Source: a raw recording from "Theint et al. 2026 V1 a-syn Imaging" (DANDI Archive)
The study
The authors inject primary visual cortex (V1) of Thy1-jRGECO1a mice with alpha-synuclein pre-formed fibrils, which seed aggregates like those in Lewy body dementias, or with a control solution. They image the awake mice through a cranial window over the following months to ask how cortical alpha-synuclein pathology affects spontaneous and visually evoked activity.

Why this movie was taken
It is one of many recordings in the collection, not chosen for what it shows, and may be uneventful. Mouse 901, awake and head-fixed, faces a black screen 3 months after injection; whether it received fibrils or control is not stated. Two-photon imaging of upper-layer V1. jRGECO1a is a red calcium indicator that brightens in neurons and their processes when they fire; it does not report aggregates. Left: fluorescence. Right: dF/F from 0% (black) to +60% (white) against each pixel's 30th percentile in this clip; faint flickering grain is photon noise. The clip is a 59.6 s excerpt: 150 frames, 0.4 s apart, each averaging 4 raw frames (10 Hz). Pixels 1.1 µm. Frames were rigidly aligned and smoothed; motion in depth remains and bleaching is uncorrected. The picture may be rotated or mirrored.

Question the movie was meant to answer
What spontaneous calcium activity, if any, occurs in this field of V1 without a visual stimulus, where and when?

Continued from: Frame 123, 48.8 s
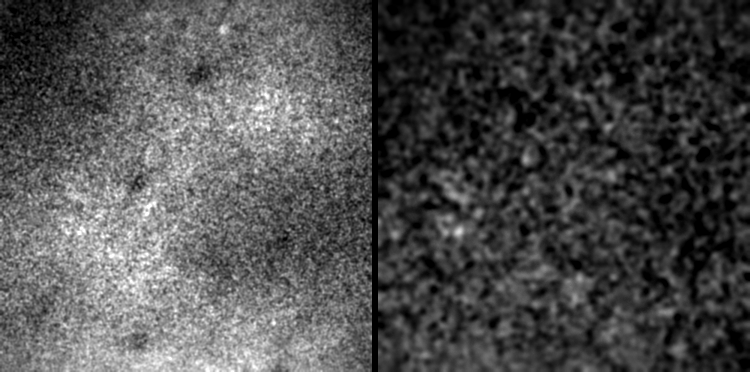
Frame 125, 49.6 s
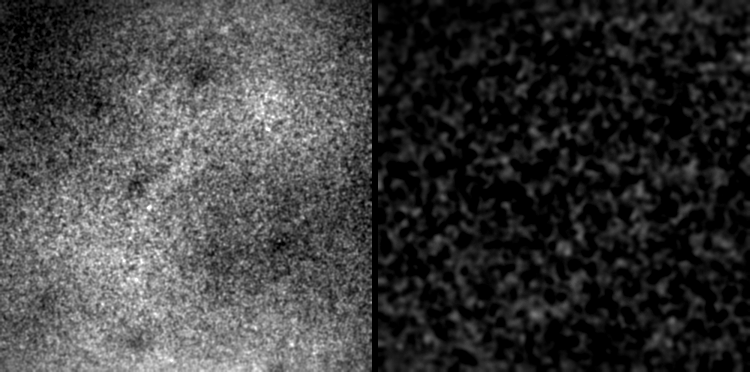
The neuropil loses part of its shared signal in two steps, from about 10% dF/F at 48.8 s to 7% at 49.2 s and 4% at 49.6 s, so it is low but not yet at baseline. A fall over about 0.8 s is slower than the indicator's own fading, so synchronous input to the dendrites and axons is probably tapering off. The dark gap in the broad dim area has its usual contrast here, so this decline carries no sign of a focus change.

The site in the lower neuropil loses its bright core within one step. Thy1-jRGECO1a can fade that fast after a short burst, so the loss does not argue against firing, but with only one bright frame the evidence for it stays weak. The oval above the resting point is also gone by 49.2 s and the rounded patch leaves at most a trace, so neither is established as a firing soma.

The upper-edge disc is fairly bright at 49.2 s and dims at 49.6 s, a change of its own, while the mid-tissue resting point remains.

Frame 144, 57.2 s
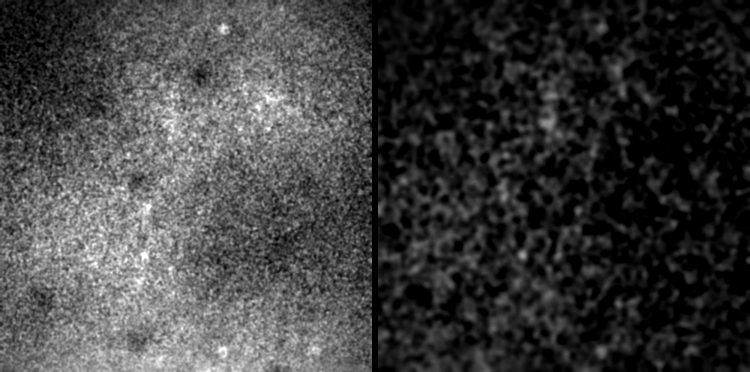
The upper-edge cell fires again. Its disc, about 9 µm across, is dim at 49.6 s, climbs to about twice its surroundings at 50.8 s, holds there through 51.6 s, falls back by 52.4 s and brightens again at 57.2 s. A plateau of more than a second, compared with an indicator half-decay under 0.2 s in Thy1-jRGECO1a layer 2/3 cells (PMC6181368), suggests a train of spikes. The neuropil stays low during it, so the drive is not the shared one.

The neuropil's shared signal is modest through 54.0 s, mostly 2–6%, with a diffuse central patch at 52.0 s, then sinks to its lowest of the recording so far at 55.2–55.6 s, below 0.5%, and recovers to about 5% by 57.2 s. The recovery is strongest on the side of the lower bright tissue and nearly absent in the dim area, as regional synchronous input could be.

A point in the lower tissue flares at 56.0 s. At 57.2 s a weak rise returns in the lower-middle tissue at the place active at 21.2 and 37.2 s, and the lower-edge cell of 15.2, 30.0 and 34.0 s brightens once more. Recurrence at known sites makes firing there more likely than noise.

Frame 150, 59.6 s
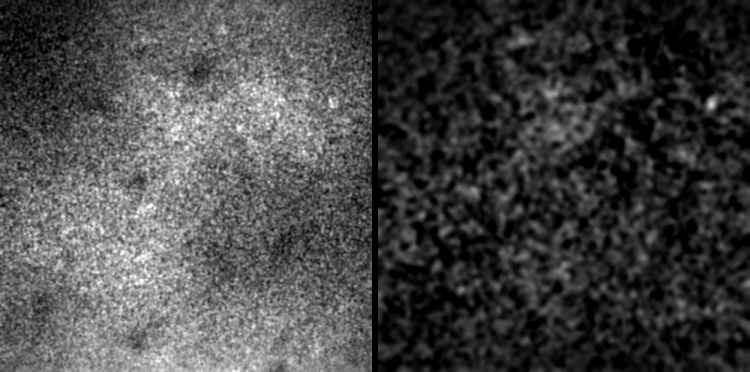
Two neurons far apart fire together near the end. The upper-edge disc dims at 57.6 s, is bright at 58.0 s, peaks at 58.4 s and fades through 58.8 and 59.2 s. The lower-edge cell, bright at 57.2–57.6 s, dips at 58.0 s, flares at 58.4 s and is gone by 58.8 s. Both are about 10 µm across and the fast indicator allows the abrupt loss, so each trace fits bursts of spikes. Because the upper cell is already bright when the lower one dips, a focal plane crossing both explains this poorly; chance or shared input are better readings.

The neuropil's shared signal falls to 2% at 58.0 s, returns to about 5% by 58.8 s and rises to 7.5% at 59.6 s, with a patch in the upper-middle tissue where local input is possible. A cell-body-sized spot beside the bright upper neuropil flares in the last frame, with its decay unseen.

Across this minute, the field shows sparse, brief transients at cell-body-sized sites, several of them recurring, on top of a fluctuating neuropil signal. Firing of somata is therefore probable, though the dim field does not show their outlines well. Nothing here indicates treatment or pathology.

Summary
In this awake, unstimulated V1, jRGECO1a reports two kinds of activity: a signal shared by the neuropil of dendrites and axons, and sparse brief transients at single sites. In Thy1-jRGECO1a layer 2/3 cells the signal halves in 0.11–0.18 s (PMC6181368), so changes within one 0.4 s frame are expected. The neuropil rose and fell repeatedly, with its strongest highs at 4.8, 19.6, 27.6 and 47.6 s (about 10–13% dF/F) and its deepest lows at 3.6, 31.2, 47.2 and 55.2–55.6 s (below 1%). Vessel gaps changed proportionally less than the neuropil around them, and compact resting points kept their contrast. A change in overall brightness therefore fits poorly, and movement in depth is not excluded but shows no sign.

About 27 clear local transients appeared at some 24 places, on average about 10 µm across, the size of cell bodies and too large for boutons. Most rose in one or two frames and lost over half their signal in the next. Ring-shaped cell bodies in another recording from this mouse show transients of the same size and decay, but many more of them.

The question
Yes, spontaneous activity occurs, and it is sparse and scattered. The best local events are in the lower edge region at 15.2–15.6 s, the bright upper neuropil at 11.2–11.6, 17.2–17.6 and 19.6–20.0 s (one recurring site), the upper edge at 18.0 and 21.2–23.2 s, the lower-middle tissue at 28.0–29.2 s, the upper-middle tissue at 33.6–34.4 s, and the lower edge at 34.8–36.4 s. Several sites recur, including one near the lower edge at 15.2, 22.4, 30.0, 34.0, 57.2 and 58.4 s. A cell-sized disc near the upper edge is active for long spells (6.4–8.0, most of 33.6–44.0, 50.8–52.0 and 58.0–58.8 s), often while the neuropil is low. These sites are probably somata or parts of somata, although the dim field does not outline them. Synchronous input to the neuropil is the likely source of the shared signal, but behaviour was not shown. The movie says nothing about treatment or pathology.

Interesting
1. The upper-edge disc stayed bright for seconds, far longer than the indicator needs to fade, and independently of the neuropil. It may be a neuron with its own prolonged drive, or one with unusually high calcium. Confidence is moderate; slow drift in depth is the main rival. A calcium-insensitive second fluorophore or fast multi-plane imaging would separate them.

2. The neuropil's rises differed by region: central and lower tissue at 27.6 s, upper tissue at 16.4 s. This could mean locally organised input or arousal-linked waves. Confidence is low to moderate. Recording pupil and running, or comparing the pattern with retinotopic maps, would test it.

3. Some distant cells brightened together, as at 30.0, 34.0, 37.2 and 58.4 s. Small co-active groups are possible, but with so few events chance is not excluded. Longer recordings with a test against shuffled event times would decide.

